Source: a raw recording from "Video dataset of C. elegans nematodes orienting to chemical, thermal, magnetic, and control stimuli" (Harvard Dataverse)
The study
The authors film groups of wild-type C. elegans in chemical, thermal or magnetic gradients and in control conditions, and track body centroids to compare migration strategies.

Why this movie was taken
It is one of many repeat assays, here in a linear thermal gradient. Nominally 20-30 N2 day-1 adults, raised at 25 C, are placed in a droplet at the centre of a 10 cm agar square, at about 23 C in a 0.5 C/cm gradient (20 to 25 C edge to edge) present throughout. The gradient's direction in the image is unknown. Worms can crawl away only once the droplet is absorbed, at an unrecorded time. Single greyscale USB-microscope view, no fluorescent marker: worms are small bright curves that merge when clumped and may leave or re-enter. Only the central ~36 mm is seen, roughly 56 µm/pixel (inferred). 360 frames, 5 s apart, about 30 min (inferred; no timestamps); body undulations are not resolved. Processing subtracts a blurred copy, dims static background and long-stationary worms, and leaves dark halos around clumps. Fixed lines or marks are taken to be plate features, reflections or pen marks of unknown meaning.

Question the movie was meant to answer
How do worms released together move and distribute over time in a thermal gradient, and is any direction favoured?

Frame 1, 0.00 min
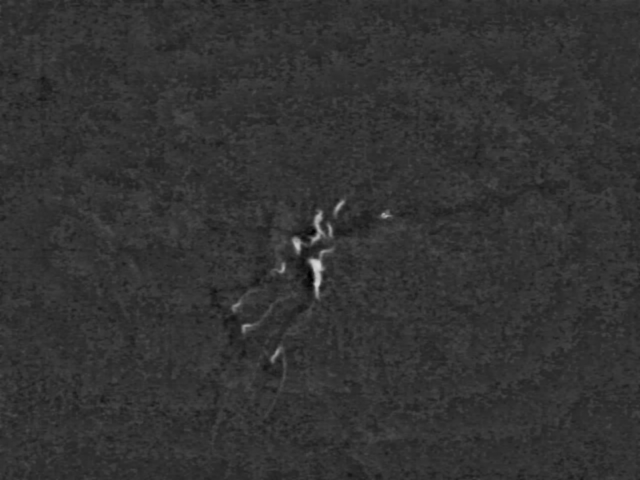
The system is a group of adult *C. elegans* released together in a thermal gradient. Each worm is about a millimetre long and crawls by passing dorsoventral bends along its body-wall muscles, gripping the agar through a thin water film. From other work, the paired AFD neurons sense small temperature changes, and they and their downstream interneurons store a memory of cultivation temperature. The circuit biases turns and the length and direction of runs. These worms were raised at 25 C and start near 23 C, so simple thermotaxis would predict a drift toward warmth. Warm-seeking is much less dependable than cold-seeking, however, and one group found no bias up the gradient below the cultivation set-point (PMC1450292). The assay asks whether any bias emerges from the spread.

Dispersal has already begun. The brightest mass probably holds several overlapping worms, still together at the release site, while smaller groups and single curved bodies lie around it. The farthest are roughly 6 mm from the site's centre, about six body lengths. Faint sinuous lines run from near the clump to several of the leavers, and one forks and continues past its worm. These are probably crawling tracks pressed into the agar, which suggests that at least part of the droplet was absorbed, and some wandering done, before this moment. Most of these tracks lie on one side, but a few early leavers cannot establish a preferred direction, and the gradient's orientation is unknown.

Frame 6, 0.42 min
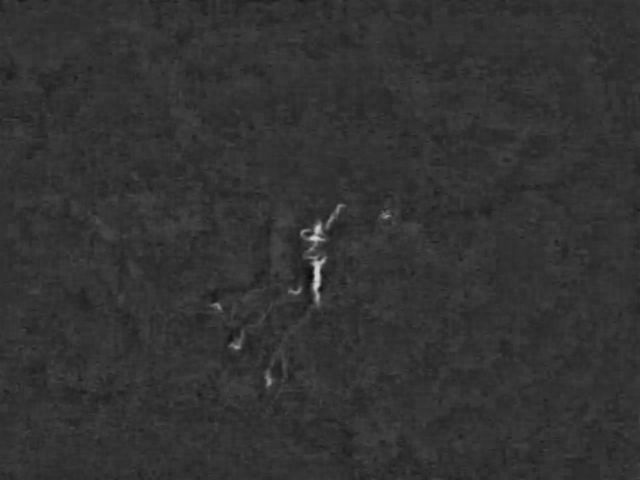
The worms that have left are exploring in short, frequently redirected runs, while the release site both sheds and takes back animals. Among the three outlying leavers, one crawls a little over a millimetre farther out. A second advances about a millimetre, then slows in a tight hook. The third approaches it and then swings back outward on a new heading, covering about 2 mm of path. In other work, such sharp reorientations keep a worm in place during the local search that follows removal from food (PMC4358340), and AFD input adjusts how often they occur. Here they could equally follow contact or the recent handling.

At the clump, a single worm crawls back into the cluster as another detaches and heads toward the leavers, so the number free hardly changes. Other bodies bend and loop almost in place, perhaps held by residual liquid or by contact with neighbours. The small isolated spot on the opposite side is probably a fixed feature of the setup rather than a worm, because it also appears at nearly the same place in a replicate assay. No direction is yet favoured.

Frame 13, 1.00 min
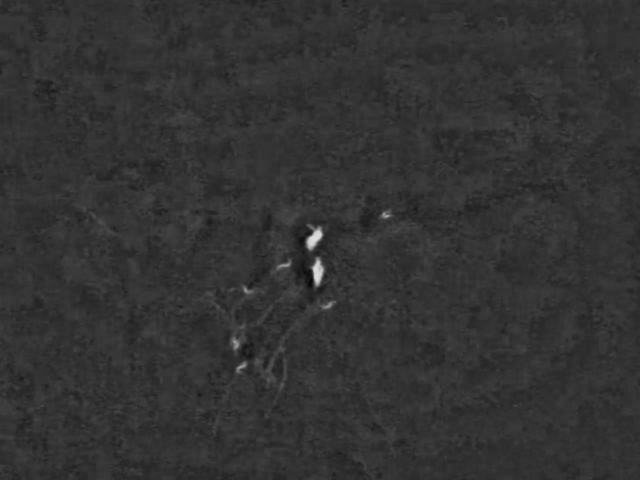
The worms left at the release site have packed together: loosely linked loops and bodies have condensed into two compact clusters about 2 mm apart, with few ends projecting. The worm that had been leaving on the far side bent back and merged with the upper cluster. N2 adults aggregate little in other work because of their high NPR-1 activity, although they can gather transiently, and a shared liquid film may hold touching worms together (PMC6522220). Capillary pull from shrinking residual liquid is therefore a more likely cause than social attraction, though neither is visible here.

Release continues in single file. One worm works free of the lower cluster and, by the end, is crawling slowly off toward the side with few leavers. Among the earlier leavers, the outermost turns back and covers nearly 2 mm toward the clusters, another moves sideways toward a neighbour that makes almost no net progress, and the one nearest the clump turns away along its flank. This frequent redirection fits local search rather than a sustained thermotactic run.

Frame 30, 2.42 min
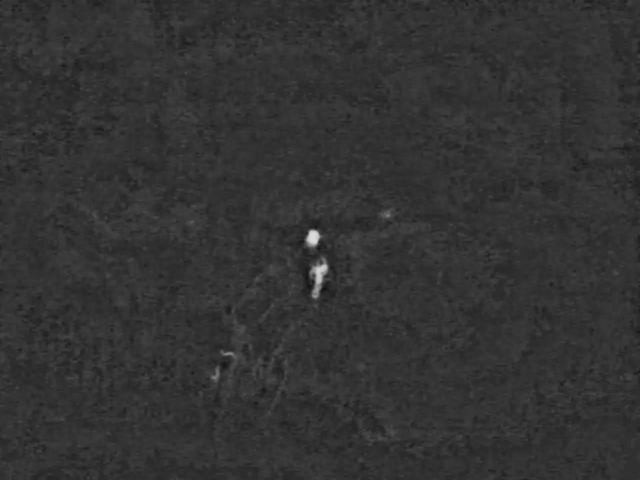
Dispersal has reversed: free worms have rejoined the release site faster than others have left it. The worm on the far flank curls round and crawls back alongside the lower cluster, joining it as a loop by about 1.7 min. Two worms on the opposite side also head inward and merge by 1.5 min. That leaves two clearly moving free worms instead of five. Opposed headings converging on one site argue against a shared thermotactic drift. Residual liquid, contact or chemical cues, or chance turns during local search could each explain the returns.

Within the clump, bodies briefly bridge the two clusters, then separate. The upper cluster rounds up to about a body length across with no projecting ends, while the lower one keeps bending and extends away from it. Capillary packing remains a plausible cause.

The two outer worms meet, crawl side by side, touch again and part, staying within a few millimetres.

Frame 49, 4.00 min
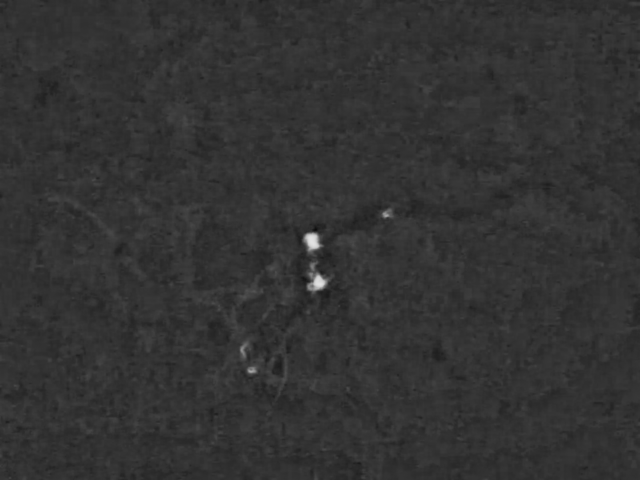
Dispersal has stalled: no worm visibly leaves the release site, and the two free worms keep searching locally. One crawls about a millimetre outward, turns back, meets the other at 3.0-3.2 min, and then (if identities hold through contact) heads partly inward, ending roughly 2 mm closer to the clusters. Its companion shifts about 1.5 mm, then stays curled almost in place from 3.5 min. Repeated reversals and a pause suggest no sustained warm-seeking run, though two animals reveal little about AFD-guided bias.

Worms in the clusters are still active. The long lower cluster draws in its trailing end, then loops form along its flank. A body end emerges from the upper cluster by 3.75 min, and by 4.0 min thin bodies span much of the gap. Bending without escape fits capillary restraint, but contact or remaining liquid could act similarly.

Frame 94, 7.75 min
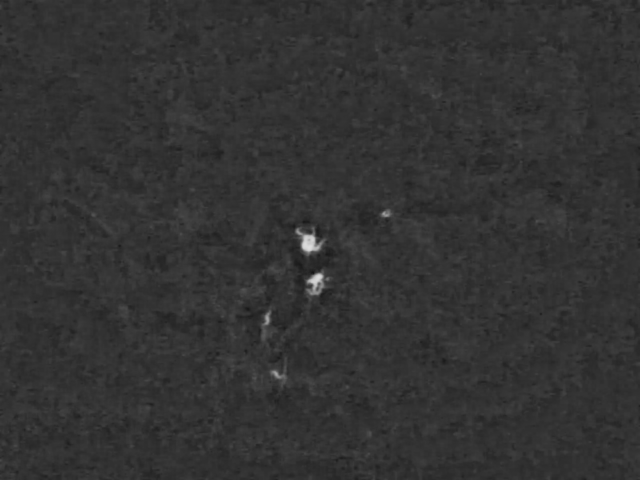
The clusters are loosening, and one worm crosses directly between them. The bodies spanning the gap are gone by about 4.25 min, leaving two compact masses. From about 5.8 min both clusters show internal loops and projecting ends. One body then extends from the lower cluster, lies fully clear of both groups at about 5.9 min, and is drawn along the upper cluster's flank by 6.1 min, so a single worm probably left one group and joined the other, about 2 mm away, within some 15 s. Whatever holds these worms, an individual can break it and crawl at normal speed, which fits weakening or uneven capillary and contact restraint better than firm trapping. By the end the upper cluster extends bodies on opposite sides, but no other worm clearly escapes.

The two free worms continue local search. They lie side by side by about 5.3 min, tangle by 6.5 min, then separate. One, whose identity is uncertain after contact, crawls roughly 2.8 mm back toward the lower cluster by 7.75 min, while its companion flexes with little net progress. Contact, a chance reorientation or cues from the group could have prompted this run; one inward run cannot reveal an AFD-guided bias.

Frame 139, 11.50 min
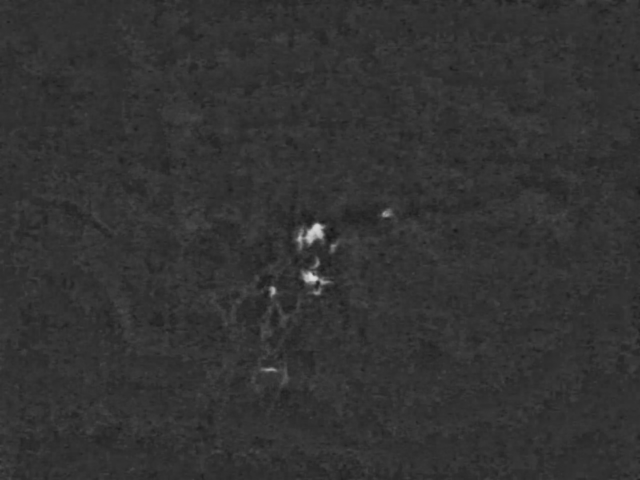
The release site is shedding worms again after first taking one back. The inward-running worm is no longer separate by 8.1 min, and a body lies just outside the lower cluster at 8.3 min, so it probably rejoined. Body ends then probe from both clusters, and one body lies across the gap.

By 10.8 min, one worm is free of the lower cluster and another lies just off the upper cluster's far flank. The first, if the same animal, then veers sideways for about 1.7 mm; the second stays within about a body length. Weakening capillary hold would fit this piecemeal escape, as would a chance gain of traction by constantly bending worms. Departures on opposite flanks still show no shared thermotactic bias.

The outermost worm flexes almost in place, makes an excursion of under a millimetre and back around 10 min, then straightens and shifts roughly half a millimetre, so it is pausing rather than paralysed or firmly stuck. Branching tracks on its side record repeated local search, not a single outward run.

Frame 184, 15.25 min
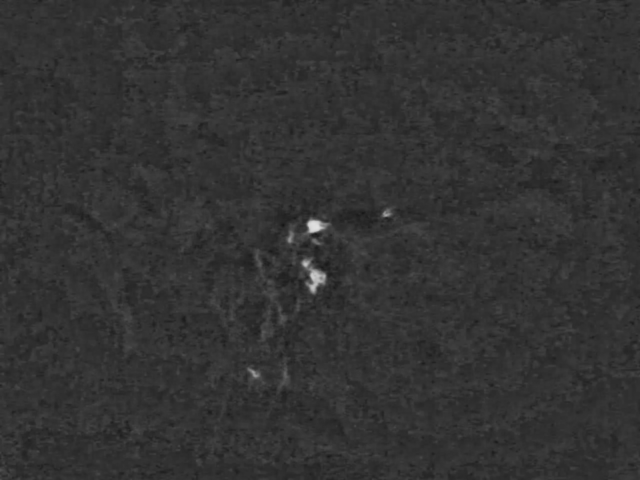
The release site has taken its latest leavers back, so the piecemeal escape at 11.5 min did not become dispersal. The worm off the lower cluster crawls about 2 mm along the clusters' side, apparently pressing a fresh track into the agar. At 12.0 min it turns sharply inward and by about 12.3 min touches a body stretched out from the upper cluster. A worm left hanging beside the gap, perhaps the same one, then slides down and joins the lower cluster at about 13.0 min. The worm on the opposite flank draws in by about 12.4 min. These opposed returns again argue against a shared thermotactic run; local search, contact or group cues could explain them. One clearly free animal remains, while another body comes off the upper cluster at about 13.0 min and lingers within a millimetre or so of it.

Worms at the site remain active. From about 12.3 to 14.7 min, bodies arc through and around the gap, and one projects from the upper cluster's far flank before most draw back into two masses. Arcs around a common centre might mean a shrinking droplet's edge guides or holds them, but no liquid is visible.

The outermost worm shifts about a millimetre by 12.2 min, curls, straightens and then partly backtracks, so it is neither paralysed nor dispersing.

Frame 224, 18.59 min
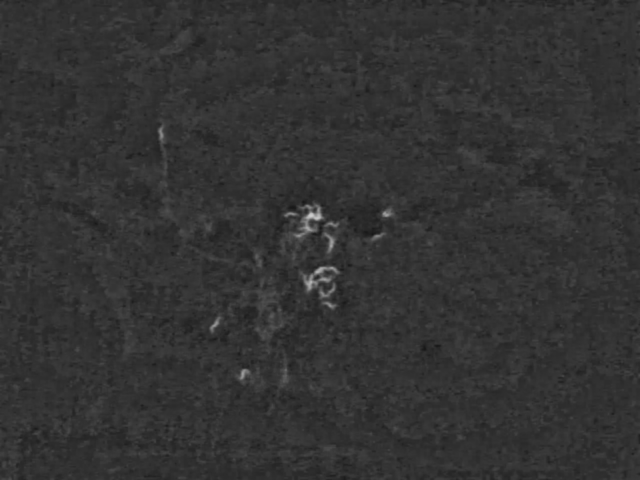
Both clusters are coming apart, and dispersal finally looks under way. They first tightened, becoming compact and nearly round by about 16 min, though single worms still slipped out: one left beside the gap at about 15.3 min, and another stretched from the lower cluster and reached the upper one's far flank by 16.1 min. Both clusters then extended bodies from their flanks, and between 18.0 and 18.6 min they unravelled into separate curved worms. Near-simultaneous release suggests a shared physical cause, probably the last liquid soaking in and its capillary grip failing, though a disturbance could also trigger it. A no-stimulus control also stays clumped for many minutes before loosening, so a thermal gradient is not needed for late release.

One worm, probably from the lower cluster, has made the first long run: about 5-6 mm by 18.0 min, then a sharp turn and another 6-7 mm, pressing a straight track. That is roughly 0.2 mm/s, normal free crawling. The worm that left at 15.3 min searches among the old tracks and then appears to leave on the same side, while a third moves out oppositely. The outermost worm barely shifts. Divergent headings and the runner's turn still reveal no thermotactic bias.

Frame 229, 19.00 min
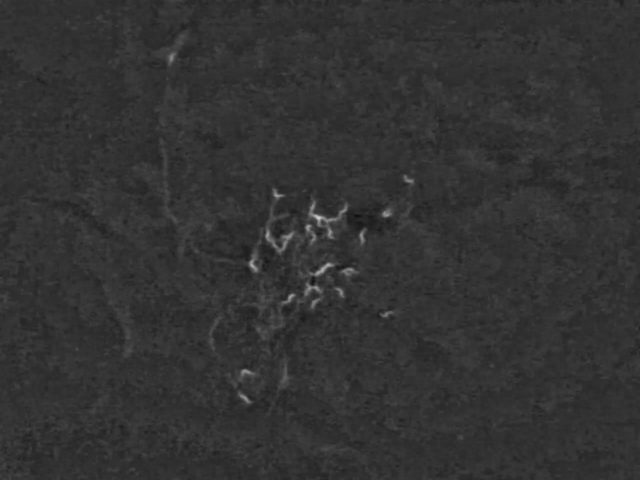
The clusters have come apart almost together: within 25 s the two groups have opened into a loose field of mostly separate worms, leaving only small overlapping groups. Worms escape on several flanks and sweep across the former gap. Such abrupt release of animals that bent for minutes with few escapes strengthens the idea that capillary restraint failed at both sites, although the liquid remains unseen and mutual disturbance could have helped. Most of these worms are now separate, but they are still within a few millimetres of the release site, so this is separation more than dispersal.

The long runner continues almost straight for about 4 mm, near 0.17 mm/s, and is now some 13 mm from the site. Three others also make sustained outward progress: one curves 4-5 mm past the outermost worm, one runs about 4 mm past the fixed bright spot, and one runs about 3 mm from the lower cluster before slowing and bending. The outermost worm mostly flexes in place despite the close encounter.

Departures remain roughly radial, so the gradient shows no clear bias yet; release geometry probably dominates.

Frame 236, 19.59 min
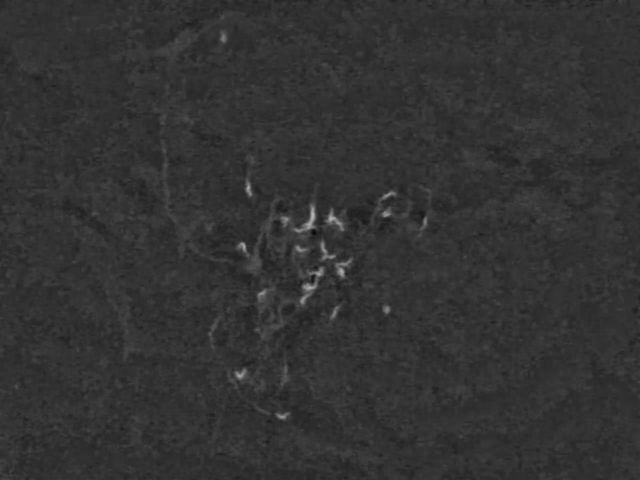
The worms are free but still reorienting often, so the outward burst is giving way to looping search near the release site. The long runner veers off and covers about 4 mm in 25 s (near 0.16 mm/s), reaching about 14 mm from the site, then turns sharply at about 19.4 min and heads partly back. A worm leaving the upper cluster tightens into a curl at about the same time and reverses course, probably by an omega turn. The worm that had run past the fixed bright spot curves round beyond it and runs sideways, while another worm crawls out along the same path. In other work AFD responds to hundredths of a degree. A 4 mm run here could change temperature by at most 0.2 C, enough to influence turning, but handling, food absence or chance could also explain these turns.

Most worms still bend and cross between the two sites, some curving around the lower one: they have separated, but few have travelled far. Lingering liquid or group cues may hold them, and no direction is favoured.

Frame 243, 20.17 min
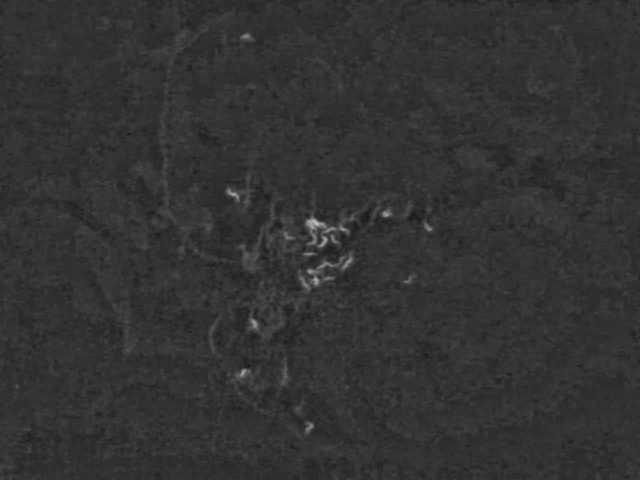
The release site is regaining worms, and those still there are regathering into two loose groups. A worm that had just crawled out past the fixed bright spot loops round and comes about 2.5 mm back to the upper group by 20.0 min, while an earlier leaver on that side stays out with almost no net progress. Another reaches the central field from the opposite flank after a similar distance, and a third comes nearly 3 mm back to the lower group. Capillary force cannot pull worms over millimetres, so these animals came back under their own locomotion, by local search, chance turns or perhaps group cues. Residual liquid could only hold them after arrival.

Around 20.0 min bodies curve around the gap, then sort into two bands, still bending and not packed.

The long runner goes forward about 1.3 mm, backs up roughly 1 mm, then advances again. Another outlying worm cuts slightly inward, pauses for about 15 s, then moves about a millimetre outward. A tightly balled worm uncurls and crawls off; its later identity is uncertain. Such frequent reversals and mixed headings show search, with no direction favoured.

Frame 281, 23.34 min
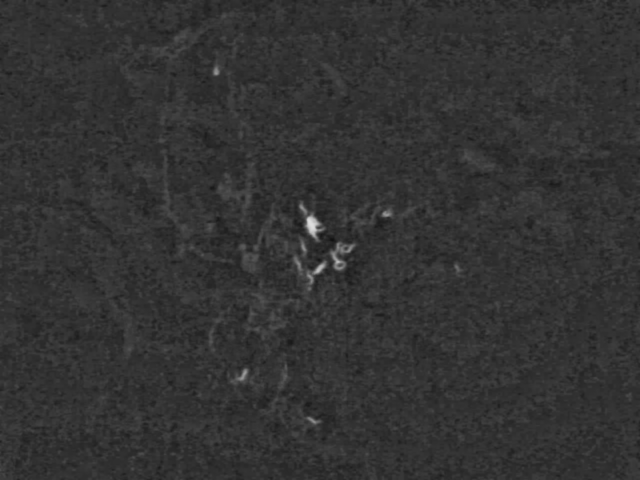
Worms are regathering at the release site around an empty centre, so the burst of separation has largely reversed. By 20.7 min they form a broken ring about 3 mm across, joined by stragglers: one crawls about 4 mm in on the lower group's flank, and the worm that had curled at 19.4 min comes nearly 3 mm back to the upper group by about 21.3 min. Those at the upper site then pack into a rounded mass by 21.75 min, which stretches and projects bodies by 23.3 min, while those at the lower site remain looser, two forming loops. An arc around an open middle could trace the rim of a shrinking liquid patch, although no liquid is visible. Local contact or cues must also be considered, since only one side packs tightly.

Outlying worms still retrace their routes. The probable long runner heads about 5 mm inward by 21.25 min, then turns and goes back out some 4 mm, at first close to its own track. A searcher among the old tracks wanders in and appears to join the lower group, while another worm lingers on the opposite flank, then runs about 3 mm outward. Such reversals suggest search, not sustained warm-seeking.

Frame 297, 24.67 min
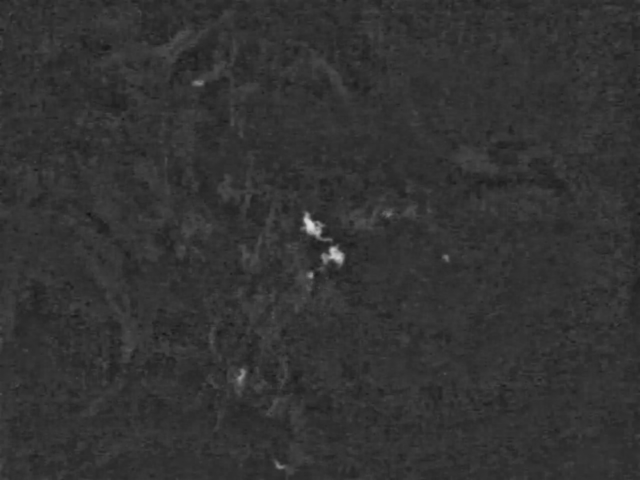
Worms still at the release site have repacked: the open arc of 23.34 min condenses into two compact masses about 2 mm apart. Lower worms link into a bending chain by 23.6 min and contract into a tight mass by 24.67 min, leaving one small body apart. Flank worms probably join the upper cluster, although dimming of stationary bodies could also hide them. The upper cluster then stretches a thin body toward its neighbour. Capillary hold should weaken as liquid soaks in, so repeated loosening and repacking suggests that contact or group cues contribute, unless liquid persists.

Three of the four outlying worms have mostly slowed. The probable long runner bends and shifts only about 1.2 mm in 80 s, roughly a tenth of its earlier net speed; the long-paused worm barely moves, and the one beyond the lower cluster ends less than a millimetre closer in. On the side opposite the runner, a fourth moves about 3 mm outward, pausing midway, to some 13 mm from the site. Low locomotion and opposed positions show no warm-seeking bias.

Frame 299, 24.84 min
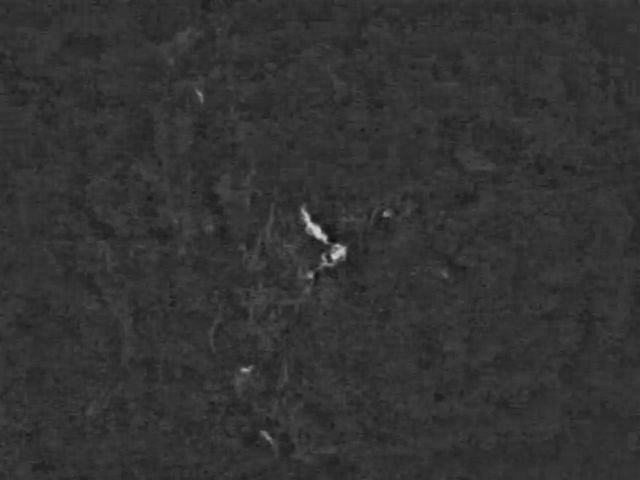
Worms at the release site are loosening again and linking the two clusters into one chain. In 10 s the upper group stretches to about 2.4 mm, with one end extending outward and the other meeting the lower group. The lower group opens a loop and sends a thin body toward the small one lying apart. Active bending and sliding along neighbours probably drives this rearrangement. Contact or a thin liquid film could keep them joined, but neither cause can be separated here, and no worm escapes.

The outlying worms are active too. The one that had just run outward, away from the long runner's side, has reversed and covers about 1.8 mm back toward the release site, near 0.18 mm/s. The probable long runner ends its pause, reorients and shifts over half a millimetre, so it was resting rather than exhausted, and the worm beyond the lower cluster travels nearly a millimetre roughly sideways. These short, differently directed movements fit renewed search and reveal no shared thermotactic heading.

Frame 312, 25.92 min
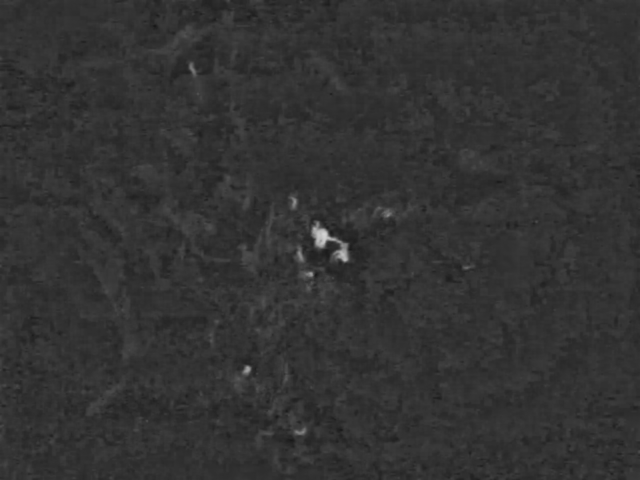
The release site is shedding worms again, a few at a time. The chain bends tighter, and by 25.17 min a thin body has separated from the lower group. It probably crawls beside the small worm lying apart, leaving two loose bodies on that flank. A body also parts briefly from the upper group at about 25.2 min and is taken back; by 25.8-25.9 min a worm is fully clear on that side, roughly 1.5 mm away. The packed worms separate briefly at about 25.3 min, then bridge again. Because single worms slip free while neighbours stay joined, local contact and chance traction probably govern release here; uneven residual liquid remains possible.

Outlying worms alternate pauses with short advances. One bends almost in place before moving about a millimetre outward, while another turns and then crawls some 2 mm sideways at roughly 0.06 mm/s, well below a free run. A third balls up in place, and the worm beyond the lower group moves about a millimetre outward, then nearly stops. These mixed headings fit local search, with no thermotactic bias evident.

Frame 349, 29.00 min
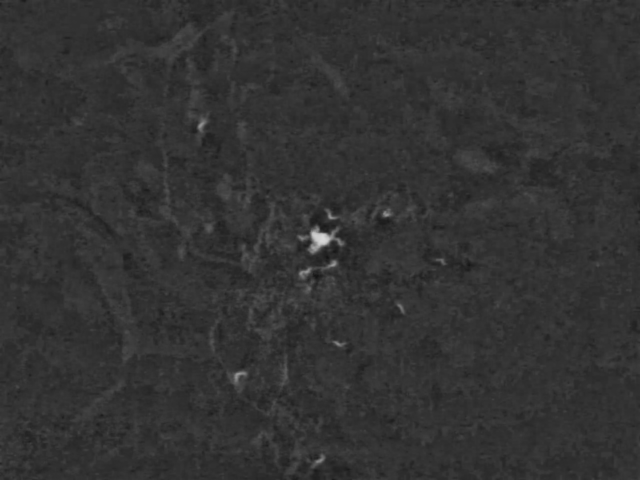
The lower group has broken up, leaving one compact cluster from which several worms now project. The worm freed by 25.92 min is no longer separate by 26.92 min and probably rejoined. The lower group tightens into a ring, bridges to the upper one, then shrinks. From about 27.6 min its members part company: one crawls some 3 mm outward, while another circles the upper group from about 28.3 min and ends alongside it, so the surviving cluster gains part of what the lower one loses. From a loose pair nearby, a further worm runs about 3.6 mm outward in the last half minute, and others stay close by. Unequal release at neighbouring sites fits uneven residual liquid, but a small group may also lose contact more easily than a large one.

Outlying worms still reverse rather than sustain runs. The worm beyond the lower group crawls more than 2 mm inward, pauses, goes back out and turns inward again. Another advances roughly 3 mm toward the release site, then nearly stops. A third reaches the edge of view, disappears and probably re-enters. These mixed headings still favour search over a shared warm-seeking drift; two new leavers on one side cannot establish a bias.

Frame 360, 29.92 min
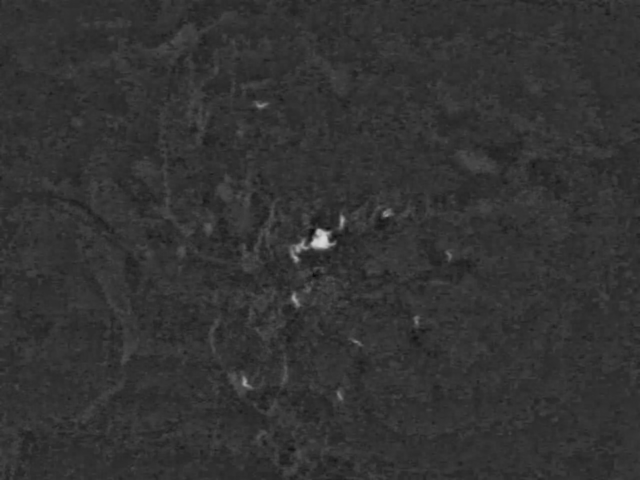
At the end of the movie, most visible free worms are still in search, and the release site still exchanges members. The remaining cluster stays compact. A body briefly parts from one flank and is no longer separate by 29.75 min. On another flank a worm comes free and links back by 29.92 min, probably joined by one of the lower pair, whose other member moves about 1.5 mm outward. Worms are being recaptured late, so contact or group cues look likelier than the original droplet, though residual liquid remains possible.

The worm near the edge of view runs about 3 mm inward by 29.34 min, near 0.15 mm/s, then slows. One on the opposite side ends a pause and runs about 3.5 mm sideways. Two others travel 1-3 mm and then reverse.

More free worms now lie on the lower group's side, but some emerged there and their headings conflict. The farthest worms in view are about 9 mm out, in different directions, at most 0.45 C from their start. These frames therefore show slow, locally reversing dispersal without demonstrable thermotactic bias, not evidence that AFD sensing fails.

